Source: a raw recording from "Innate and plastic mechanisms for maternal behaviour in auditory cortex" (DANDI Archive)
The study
Mouse pups away from the nest emit ultrasonic distress calls, and virgin females can learn to retrieve them while co-housed with a mother and litter. The authors image calcium in excitatory or inhibitory neurons of the auditory cortex of female mice during pure tones, recorded pup calls and calls morphed in tempo.

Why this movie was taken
It is one of many recordings made to compare cortical responses at different stages of experience. This C57BL/6 virgin female was tested for retrieval every 12 hours and imaged at the stage when she had just begun to retrieve. Prototypical calls, those with the most common interval between syllables (labelled 71b, j6a and 61f in the file), were played; sound times are not stored. Two-photon imaging in vivo, one grey panel: a calcium indicator (type not recorded) in excitatory neurons, brighter as calcium rises with firing. The clip lasts 59.14 s, 232 frames at about 3.9 per second, an excerpt of raw frames 39-272 of 1220. It is a 3-frame running mean (0.8 s), lightly smoothed, at fixed contrast, with no motion or bleaching correction, so brief events are blurred and tissue movement remains. Scale not recorded; the picture may be rotated or mirrored. It was not chosen for its content and may be uneventful.

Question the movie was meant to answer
Do excitatory neurons in the field change brightness while prototypical pup calls are played, and if so which ones and when?

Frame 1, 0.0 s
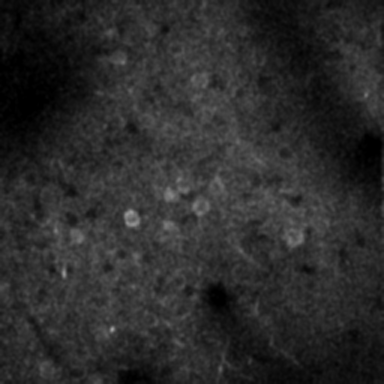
This is a patch of auditory cortex in an awake or lightly restrained female (the state is not recorded), where excitatory neurons carry a calcium indicator. When such a neuron fires, voltage-gated channels admit calcium, the indicator brightens within a fraction of a second, and it fades over about a second or more as calcium is pumped out. Pup calls reach these cells through the cochlea, brainstem and thalamus, while local inhibition typically keeps excitatory responses sparse and brief. The experiment asks which cells respond to calls of the commonest tempo in a virgin who has just begun retrieving, when experience may be reshaping call tuning.

At this moment the field looks mostly quiet. About ten somata stand out from a dim neuropil of fine dendrites and axons, several as rings because the indicator fills the cytoplasm and is excluded from the nucleus. The brightest is a compact ring left of a loose central cluster; one frame cannot tell whether it is firing or simply holds more indicator. Small dark round gaps are probably unlabelled or weakly labelled cells and cross-cut capillaries, and the broad dark bands are probably shadows of surface vessels, where activity would be harder to detect.

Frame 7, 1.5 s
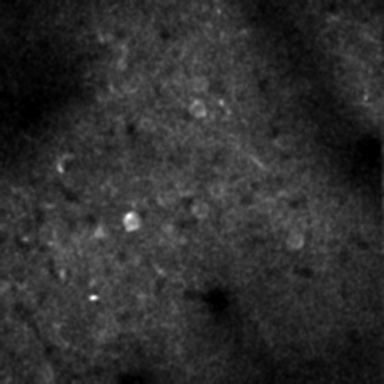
The first excitatory neurons probably fire here. The bright ring cell dims slightly to 1.0 s, then triples its calcium signal by 1.5 s without moving out of outline. A triangular soma to its left climbs to a peak near 1.3 s and is already falling, and a second ring-shaped soma, in the upper middle of the field, appears almost entirely in the last quarter second. Several thin processes on the left side of the field light up with them. Near-simultaneous, cell-specific rises like these suit spikes admitting calcium, and processes of cells outside the plane may be active too.

The tissue also moves a little. The central cluster fades, some unlabelled gaps change shape, and the steady ring cell at far right loses about a tenth of its brightness. Refocusing on that scale could modify the outlines, but it is a weak explanation for a threefold rise. A slow decay in place would strengthen the case for firing. Without sound times, these events cannot be tied to a call.

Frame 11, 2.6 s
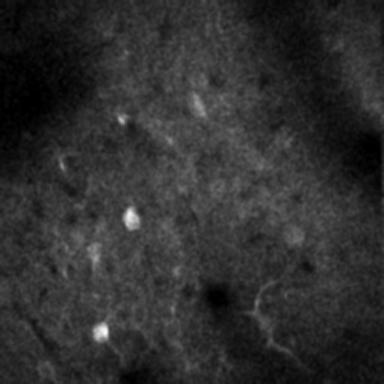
Several excitatory neurons probably fire in a staggered group while the cortex also moves in depth. The ring cell peaks near 2.0 s at almost five times its earlier low and is falling by 2.6 s. The upper ring cell peaks at the same moment and then fades. The lower-left soma, faint at 1.8 s, brightens several-fold by 2.6 s, with thin neurites showing from 2.0 s. Spikes entering soma and dendrites would explain such large rises, while the ring cell at far right barely changes.

Movement still shapes what is seen. The upper ring cell narrows to a wedge and the ring cell becomes pointed, perhaps where a dendrite leaves the soma. A branched process, probably a dendrite, appears beside the large dark gap between 2.0 and 2.6 s, through activity, focus or both. A small bright rod present at 1.5 s has faded by 2.6 s.

Shared input could recruit these neighbours, and a call is one candidate, but spontaneous network activity is another.

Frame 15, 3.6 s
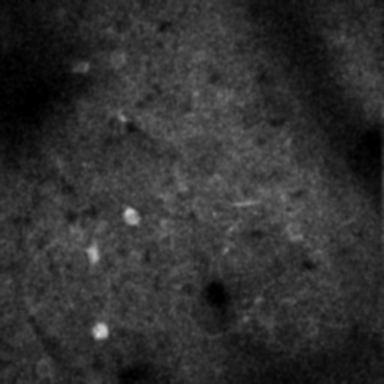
The active neurons pass their calcium peaks one after another, over a genuine shift of the focal plane. The lower-left neuron peaks near 3.1 s and an elongated soma below the ring cell rises to its own peak at about the same time, roughly doubling since 2.6 s. The ring cell, which led the group, is already clearing calcium. Staggered rises and in-place decays fit several neurons firing within about two seconds.

The branched dendrite behaves differently. It is clearest at 2.8 s, then breaks into pieces and is almost gone by 3.6 s, whereas a calcium signal clearing from a stationary dendrite should dim with its shape intact. The dendrite is therefore probably leaving the plane. Another thin neurite, running across the tissue, comes into view from 2.8 s and persists, and two dim somata appear beside the upper-left shadow.

The somata stay recognisable, so the shift is probably small compared with a cell body. Some of their dimming may be sectioning, but calcium clearance probably dominates.

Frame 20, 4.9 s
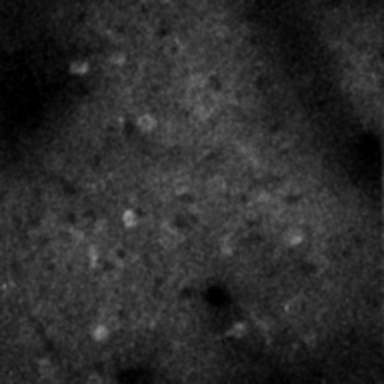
The neurons that have just fired are probably clearing calcium. The ring cell, the elongated soma and the lower-left soma each lose between about 40% and two thirds of their signal from 3.6 to 4.9 s while holding their positions, and the ring cell at far right does not dim. A half-time of one to two seconds suits pumps and intracellular stores restoring resting calcium. The ring cell also regains a dark nucleus, which fits a falling load as well as a slightly different section.

The plane is still moving. The thin neurite running across the tissue is gone by about 4.1 s. A curved process above the large dark gap sharpens at 3.8–4.1 s and then breaks into beads. It lies well away from the branched dendrite seen earlier, so it need not be the same process. Unlabelled gaps do not yet resemble their opening pattern, so the tissue has not returned to its first depth. A ring-shaped soma emerges beside the small upper dark gap by 4.9 s, with no sharp rise yet.

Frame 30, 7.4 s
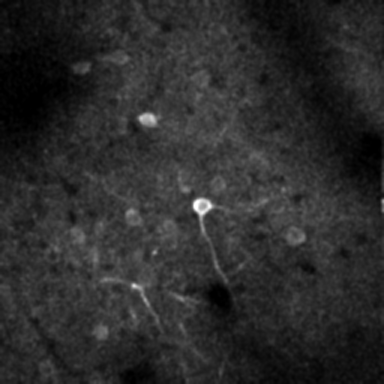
Two further excitatory neurons probably fire in succession. The soma beside the small upper dark gap brightens steeply between 5.6 and 6.1 s, stays bright to 6.9 s with a short process showing, then fades by 7.4 s. This rise and decay in place suits a spike burst followed by calcium clearance, although some refocusing around 6.1 s could have enlarged the rise.

The central neuron is stronger evidence. A faint ring with a stub of process at 6.9 s, it becomes the brightest cell by 7.4 s, along with its long dendrites, while neighbouring somata and dark gaps keep their outlines. Calcium probably enters both compartments as spikes travel back into the dendrites and open voltage-gated channels. Branched neurites to its lower left also light up; their soma is not visible, so they may belong to an active cell outside the plane.

Most other somata stay dim, so the activity is sparse; whether a call drove it is unknown.

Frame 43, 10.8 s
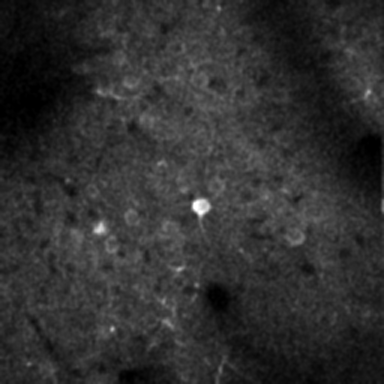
The central excitatory neuron probably keeps firing or fires again, because its calcium stays high for over three seconds. Its dendrite fades beyond the first stretch by 8.4 s, then reappears as far as the large dark gap at 9.7 s, when the soma is brightest and its dark nucleus is hidden. A second burst driving calcium into both compartments would explain this. Both are dimmer by 10.8 s.

A triangular neuron to its left probably joins in: dim at 7.4 s, it is bright by 7.9 s while nearby somata and dendrites keep their shapes. It peaks near 8.4 s, weakens by 10.2 s, then partly recovers.

The branched neurites at lower left lose one arm by 8.4 s and most of the rest by 10.2 s, and the upper soma fades smoothly to a faint ring, as expected from calcium clearance. New neurite fragments glow near the large dark gap and at the upper left by 10.8 s. The unlabelled gaps stay steady, so these are probably active processes rather than a new plane. Neither somatic rise can be tied to a call.

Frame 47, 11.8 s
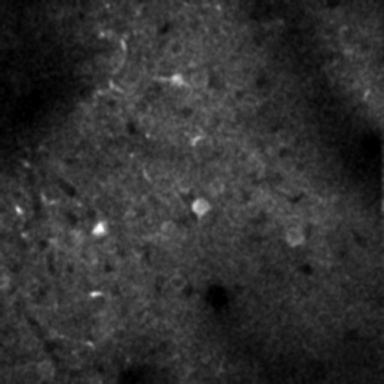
Many fine processes light up across the field within about half a second, while the central excitatory neuron clears calcium after its long active period. From about 10.8 s, thin neurites brighten at the upper left, along the left side and in the upper middle, and a small body with a sideways process beside the upper ring cell climbs steeply to 11.8 s. The unlabelled gaps keep their pattern, so activity in dendrites, axons or a cell just outside the plane explains this better than tissue movement. Some of these processes also glowed near 1.3 s, about ten seconds earlier. A shared input such as a call could recruit them, but so could a network event.

The central soma dims steadily from 10.8 to 11.8 s at about the same size, as expected of calcium extrusion and reuptake. The triangular neuron does the opposite, brightening mainly by 11.3 s and then holding, so it probably fires again with the neurites. The branched fragments seen below the central cell at 10.8 s vanish as the new set appears.

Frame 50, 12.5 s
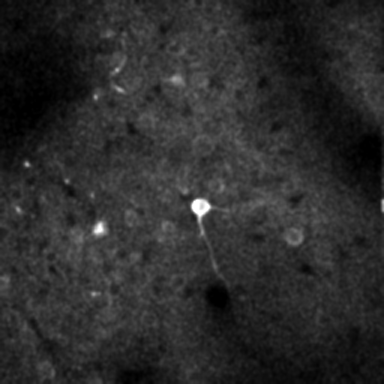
The central excitatory neuron very probably fires a new burst, its steepest rise since 7.4 s. Its soma changes little until 12.0 s, brightens by 12.3 s and then jumps by 12.5 s to near the top of the display range, so the true peak cannot be read. Its lower dendrite lights up as far as the large dark gap, and a second process appears on its right, as expected if spikes travel back and open calcium channels along the dendrites.

Neighbouring somata show nothing like this jump, the triangular neuron holds its level, and the unlabelled gaps stay steady, so refocusing is a poor explanation. The upper soma with its sideways process and several neurite fragments fade meanwhile, probably clearing calcium after their shared brightening a second earlier. The jump is therefore one cell's activity rather than a shared rise, and it could be call-driven or spontaneous.

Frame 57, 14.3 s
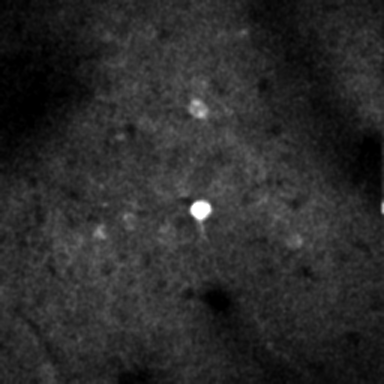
The central excitatory neuron holds a very high calcium load through this interval, so its burst probably continues or has barely begun to clear. Its soma reaches the display limit by 12.8 s, which hides the nucleus and any later peak or decay. The lower dendrite stays bright to 13.8 s, thins at 14.1 s and keeps only its first stretch by 14.3 s, as the soma rounds and shifts slightly. A brief tissue displacement comes at that moment, so the dendrite is probably leaving the plane rather than simply losing calcium.

Before it, other cells were recovering in steady tissue. The upper soma with its sideways process and the neurite fragments fade by 13.8 s, as calcium clearance would predict. The triangular neuron dims steadily, with the late displacement perhaps adding to its loss.

A ring-shaped soma in the upper middle, not distinguishable at 13.8 s, is faint at 14.1 s and bright at 14.3 s. It made a similar rapid rise near 2 s, so it probably fires again, although entry into the plane could contribute; a decay in place would favour firing.

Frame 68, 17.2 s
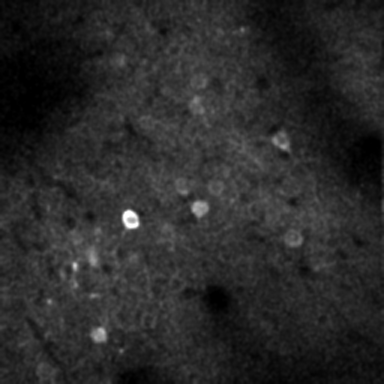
Several excitatory neurons probably fire in a staggered sequence while the central neuron clears its calcium. The upper ring peaks near 14.6 s, an elongated soma with a process below it near 15.4 s, and the lower-left soma, with fine dendrites, near 15.6 s. All three then fade in place. The same three cells rose between 1.5 and 3.1 s, and the branched dendrite beside the large dark gap also reappears near 15 s, so a recurring group of neurons is probably being recruited again.

The clearest late event is in the ring cell left of centre, which also belonged to that earlier group. It keeps a dim outline to 16.6 s, then jumps close to the display limit by 17.2 s with its nucleus still dark. A soma at the edge of the right-hand vessel shadow rises with it, from 16.6 s. Nearby cells show no such jump, so spike bursts are likelier than refocusing.

The central soma leaves the display limit only after about 15 s and declines to moderate brightness by 17.2 s, so extrusion and reuptake probably dominate. The sequence could reflect a call or spontaneous network activity.

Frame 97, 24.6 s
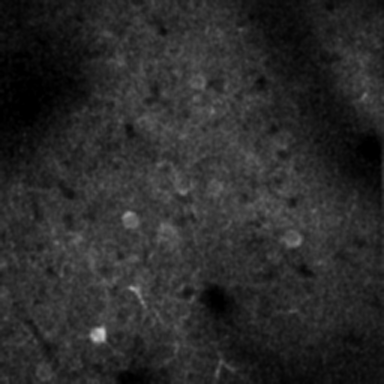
The ring cell left of centre fires further and then clears its calcium slowly, which supports the spike burst proposed at 17.2 s. Its soma fills to the display limit by 18.4 s, starts to dim by 19.7 s and fades in place to a pale disc by 24.6 s. A decline of several seconds probably reflects a large calcium load, perhaps with some continued spiking. The central neuron fades to a faint ring by 21.0 s, completing its own recovery.

The lower-left neuron probably fires again: it sinks to a faint ring by 23.3 s, then brightens sharply by 24.6 s in the same place. A branched neurite nearby lights up with it, along the path that glowed near 7.7 s, but no link to that soma can be seen.

The soma at the edge of the right-hand vessel shadow peaks near 18.4 s, again near 21.0 s, then fades in place, so it probably fires twice. At about 21.0 s, beads and neurite segments also glow near the top and left, some of them the processes that rose near 11 s. The unlabelled gaps stay steady, so active processes of cells outside the plane are the likelier cause.

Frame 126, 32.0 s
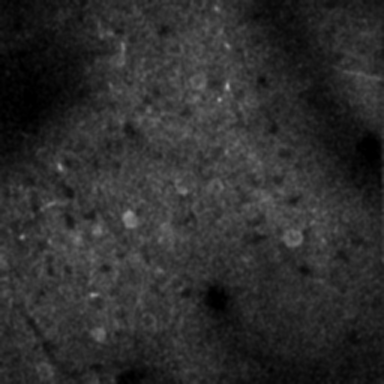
Two excitatory neurons probably fire together here. The ring cell left of centre and the lower-left neuron are both dim at 25.9 s and bright by 27.1 s, while the ring cell on the right barely changes, so a plane shift is unlikely to explain both rises. Both also belonged to the groups active near 2–3 s and 15–17 s, which favours a shared input, possibly a call, although spontaneous network activity could recruit them too.

Their calcium then diverges. The lower-left neuron, with a process lit up, is already fading by 28.2 s, whereas the ring cell climbs to the display limit, filling in over its nucleus, and clears to a pale disc by 32.0 s. It probably fired longer or took on a larger load. The branched neurite stays faint during the lower-left neuron's new rise, which weakens the link suggested by their brightening together at 24.6 s.

The beads near the top glow again near 28.2 s. By 31.5–32.0 s they brighten once more, together with scattered neurites on the left that last rose near 21 s and 11 s. The unlabelled gaps keep their pattern, so this looks like recurring activity about every ten seconds rather than movement.

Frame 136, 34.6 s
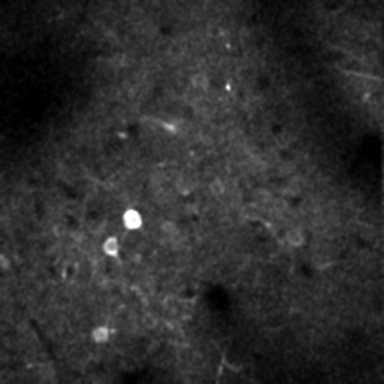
Three neighbouring excitatory neurons probably fire almost together between 34.1 and 34.6 s, the most tightly timed shared activity among these somata so far. The ring cell left of centre stays a slowly dimming disc until 34.1 s, then jumps to the display limit with its position unchanged, so a new spike burst is very likely. The lower-left neuron rises with it, repeating their pairing near 27 s and strengthening the case for shared input, call-driven or spontaneous. A ring-shaped soma just below the ring cell also appears, with a short process. It was not distinguishable at 34.1 s, so entry into the plane may contribute.

Many fine neurites light up between the lower-left neuron and the large dark gap, probably dendrites or axons of active cells, perhaps partly revealed by movement, since the right ring cell loses its sharp outline.

Earlier, a tapered process in the upper middle appears by 33.3 s, peaks near 33.8 s and fades with its shape kept while the tissue is steady, which suggests a dendrite of an active cell outside the plane.

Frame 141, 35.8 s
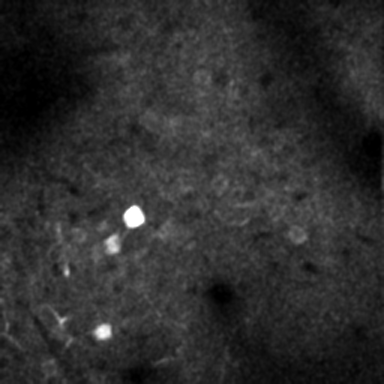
The three neighbouring excitatory neurons very probably keep firing together until about 35.1 s, then diverge. The lower-left neuron brightens in place and the soma just below the ring cell climbs from a ring to near the display limit, which strengthens firing over entry into the plane for that cell. The ring cell stays saturated, so its later calcium course is hidden.

Their processes light up alongside the somata: a dendrite rising from the lower-left neuron and a straight process leaving the ring cell toward its neighbour, as expected when spikes travel back into dendrites. This contact-like alignment does not show a synapse.

By 35.8 s the middle soma has dimmed and blurred, while the lower-left one remains bright. Clearance may contribute, but the plane is shifting: the neurites near the large dark gap vanish quickly after 35.1 s, the upper tapered process fades, and a forked neurite appears beside the lower-left neuron. Shared call input remains possible, as does spontaneous network activity.

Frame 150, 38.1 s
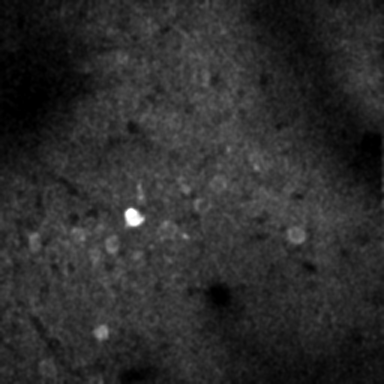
The trio of excitatory neurons is probably clearing calcium after its shared burst, each at its own pace. The middle soma dims fastest, its darker nucleus showing again by 36.4 s and only a faint ring left by 37.4 s. The lower-left neuron fades more gradually in place, then levels off above its surroundings by about 37.4 s. Pumping and reuptake suit both declines, and no shared new burst interrupts them.

The ring cell stays at the display limit until about 37.9 s and shows its first slight dimming, with a notched outline, by 38.1 s. A larger calcium load or continued spiking could explain this lag, as after its earlier bursts.

The plane is still shifting: the forked neurite is almost gone by 36.4 s, a branched process at the upper edge is visible only from 36.4 to 36.9 s, and a pale soma emerges at far left by 37.9 s. A short process above the ring cell appears from 37.4 s; it may be that cell's dendrite, but no continuous link is visible.

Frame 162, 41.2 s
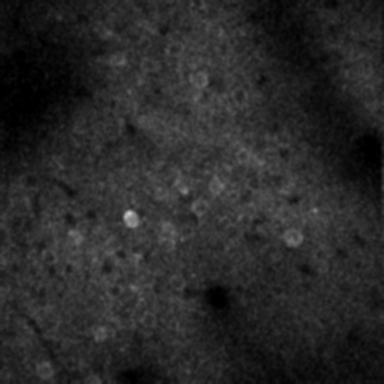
The active neurons are mainly recovering, with no clear new burst. The ring cell left of centre finally leaves the display limit: it begins to dim around 39.2 s and declines smoothly to a moderate, slightly uneven disc by 41.2 s, as expected when pumps and intracellular stores clear a large calcium load. It also loses its pointed corner by 39.2 s, and the short process above it fades by 39.7 s. Movement may therefore contribute, but the right ring cell stays similarly bright, which favours clearance as the main cause. The lower-left neuron sinks to a faint ring, and the middle soma, still visible at 38.7 s, melts into the neuropil by 41.2 s.

The plane continues to shift, since the pale far-left soma disappears by 38.7 s, unlabelled gaps become more distinct and upper rings emerge. A thin branched neurite below the ring cell appears at 40.2 s, is clearest at 40.7 s and nearly gone by 41.2 s; brief activity or passage through focus could explain it. No call-like shared rise occurs.

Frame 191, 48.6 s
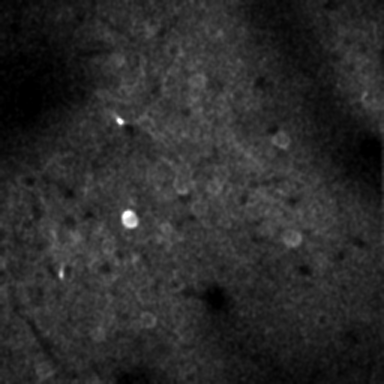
The ring cell left of centre probably fires several more bursts, now without its former partners. It keeps clearing calcium until about 42.5 s, brightens in place to a small peak near 44 s, dips, and rises again to a similar level near 45.5 s. It then declines to a dull disc by 47.4 s and jumps close to the display limit by 48.6 s. The right ring cell changes little and no neighbouring soma makes a comparable jump, so firing explains these rises better than refocusing. The lower-left neuron and middle soma stay comparatively dim, so whatever recruited the trio at 34 s is not required for this cell to fire.

The short process above it is dim during the 44 s rise, flares at 45.1 s and barely shows at 48.6 s. Its separate timing weakens the idea that it is this cell's dendrite.

The neurites at far left brighten weakly from about 41.5 s, ten seconds after their last rise, and the beads near the top glow near 44 s. A small ring near the lower-left neuron and two neurite segments brighten near 48 s. The unlabelled gaps hold steady, so local activity is likelier than a plane shift. Repeated firing by the ring cell could be call-driven or spontaneous.

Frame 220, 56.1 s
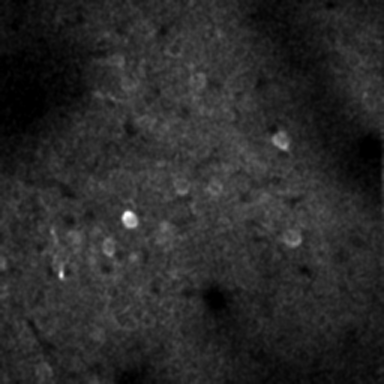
The ring cell left of centre probably keeps firing in repeated bursts, clearing part of its calcium between them. It dims to a dull disc by 51.2 s, is bright again by 52.2 s, falls back by 53.5 s, then brightens by 54.8 s and is still bright at 56.1 s. The right ring cell stays much steadier, so refocusing alone cannot explain this. Its recent peaks are about 3–4 s apart, which could follow repeated sounds or an intrinsic or network rhythm.

The soma just below and left of it, probably its former partner, brightens modestly with the 54.8 s rise and keeps a dark nucleus, so shared recruitment may be returning weakly.

The soma at the edge of the right-hand vessel shadow triples its signal within a second by 52 s, decays in place, and rises again by 56.1 s, so it probably fires twice. The branched dendrite near the large dark gap, last clear near 15 s, brightens at 51.5–52 s along with fine neurites at the top and left. The unlabelled gaps hold steady, so these are probably active processes rather than a revisited depth. Some of the neurites last rose near 31.5 and 41.6 s, which continues their ten-second recurrence.

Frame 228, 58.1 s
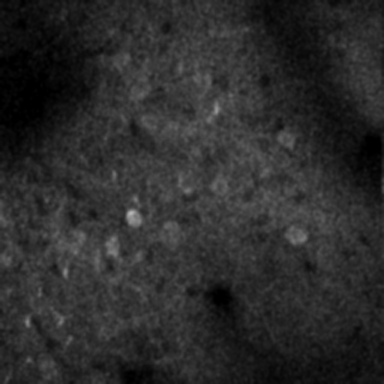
The ring cell left of centre is probably clearing calcium from its latest burst. It dims steadily from 56.3 s to a moderate disc by 58.1 s with no new rise, so its loose 3–4 s spacing is neither confirmed nor broken. The short process above it reappears at 58.1 s while the soma is fading, which again separates the process from this cell's firing.

Its probable former partner, just below and to the left, weakens at 56.8 s and then brightens from 57.1 s as the ring cell dims. Weak firing is possible, but this soma gains a pointed top and loses its dark nucleus, so sectioning at another depth may explain it.

The tissue begins to move near 57.6 s: the whole field shifts sideways slightly, the right ring cell fills in, and neurite fragments emerge at lower left and upper middle by 57.9–58.1 s. The soma at the edge of the right-hand vessel shadow had already been fading since 56.3 s, probably through calcium clearance. No clear shared, call-like rise occurs among the somata.

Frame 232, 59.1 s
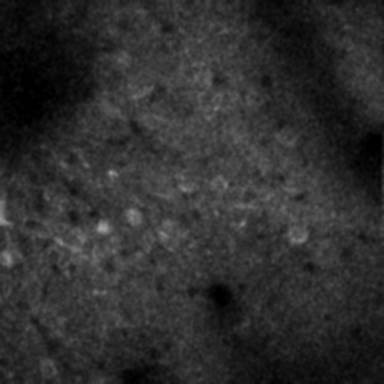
The cortex is shifting in depth again, so little of this last second can be read as firing. The right ring cell thins to a hollow ring, brightest along its lower rim, while the lower-left neurite fragments disappear. The ring cell left of centre dims further to a pale disc, and its short process fades by 59.1 s; calcium clearance probably continues, but sectioning now contributes. Its probable former partner breaks up and is nearly gone by 58.9 s, which favours focus over firing for its brightening near 58 s.

The triangular neuron just left of the ring cell is the best candidate for new activity: not distinguishable at 58.6 s, faint at 58.9 s and bright at 59.1 s. It rose equally fast near 1, 8 and 11 s, so firing is plausible, but entry into the plane is possible and the clip ends before any decay. A long neurite and a body at the left edge emerge from 58.4 s, perhaps through movement.

Overall, a few excitatory neurons fired sparsely and sometimes as recurring groups, and many fine processes brightened together about every ten seconds, but without sound times none of this can be assigned to a call.

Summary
Excitatory neurons in auditory cortex receive sound input through the thalamus. When they spike, calcium enters and the indicator brightens, then pumps and stores clear it. Over this minute a few neurons fired strongly while most stayed dim. Between about 1 and 3 s the ring cell left of centre, an upper ring cell, the lower-left neuron and an elongated soma probably fired in turn and cleared in place, although the tissue also moved in depth until about 6.5 s. The soma beside the small upper dark gap fired near 6 s. The central neuron followed with its dendrites by 7.4 s, again near 9.7 s and from 12.5 s, and recovered by 21 s. Between 14 and 17 s the group from the opening seconds rose again, ending with a large burst in the ring cell. The ring cell and lower-left neuron rose together near 27 s, and with the soma just below the ring cell at 34.6 s. From about 43 s the ring cell burst repeatedly, mostly without those partners, then faded. The tissue moved again near 35–38 s and from 57.6 s, and was mostly steady otherwise.

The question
Partly. Excitatory neurons do change brightness. The best examples are the ring cell left of centre (rises near 1.5, 17, 27, 34.5, 44–45, 48, 52 and 55 s), the lower-left neuron (2.5, 15, 24, 27 and 34.6 s), the central neuron (7.4, 9.7 and 12.5 s) and a soma at the edge of the right-hand vessel shadow (17–21, 52 and 56 s). Their rises are fast and cell-specific and fade largely in place, while the ring cell on the right stays comparatively steady, so firing is more likely than refocusing. Sound times are missing, so no rise can be assigned to a call. There is, however, a regular timing in the field that could be a response to sound, described next. The clip cannot show an effect of retrieval experience.

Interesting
First, a set of fine processes, mostly on the left and near the top, with weaker rises in the triangular neuron, brightened near 1, 11, 21, 31.5, 41.6 and 51.6 s, that is every 10.0–10.5 s. Across the field, the pattern of rises repeats at 10.2 s more strongly than in time-shuffled data, and the unlabelled gaps do not follow this period, so tissue movement is unlikely to cause it. Another recording from this mouse, with tempo-morphed calls, shows a 10.0–10.1 s recurrence, while a third recording from her and one from a pup-naive mouse do not. A repeating sound sequence is an attractive explanation. Confidence in the recurrence is fairly high and in a sound cause only moderate, because slow haemodynamic oscillations near 0.1 Hz are common in mammalian brains (PMC6099526) and an internal rhythm could have this period. Aligning the recordings to sound times would decide it.

Second, the same neurons were recruited as a group at 1–3 s and 14–17 s, and the ring cell and lower-left neuron again near 27 and 34.6 s, yet the lower-left neuron rose without the ring cell near 24 s and stayed dim during the ring cell's later bursts. They may share an input that is only sometimes engaged. Confidence is moderate; correlations across motion-corrected trials, with and without sound, would test it. In mice trained on a sound, a sparse set (about 5%) of layer 2/3 auditory cortex neurons answers it with prolonged bursts (PMC7459331); whether these cells are comparable cannot be told here.

Third, the central neuron's dendrites brightened with its soma at 7.4, 9.7 and 12.5 s in steady tissue, which suggests that spikes carry calcium into the dendrites. Confidence is moderate because small refocusing can still reveal or hide thin processes. Faster multi-plane imaging with a calcium-independent marker would separate the two.

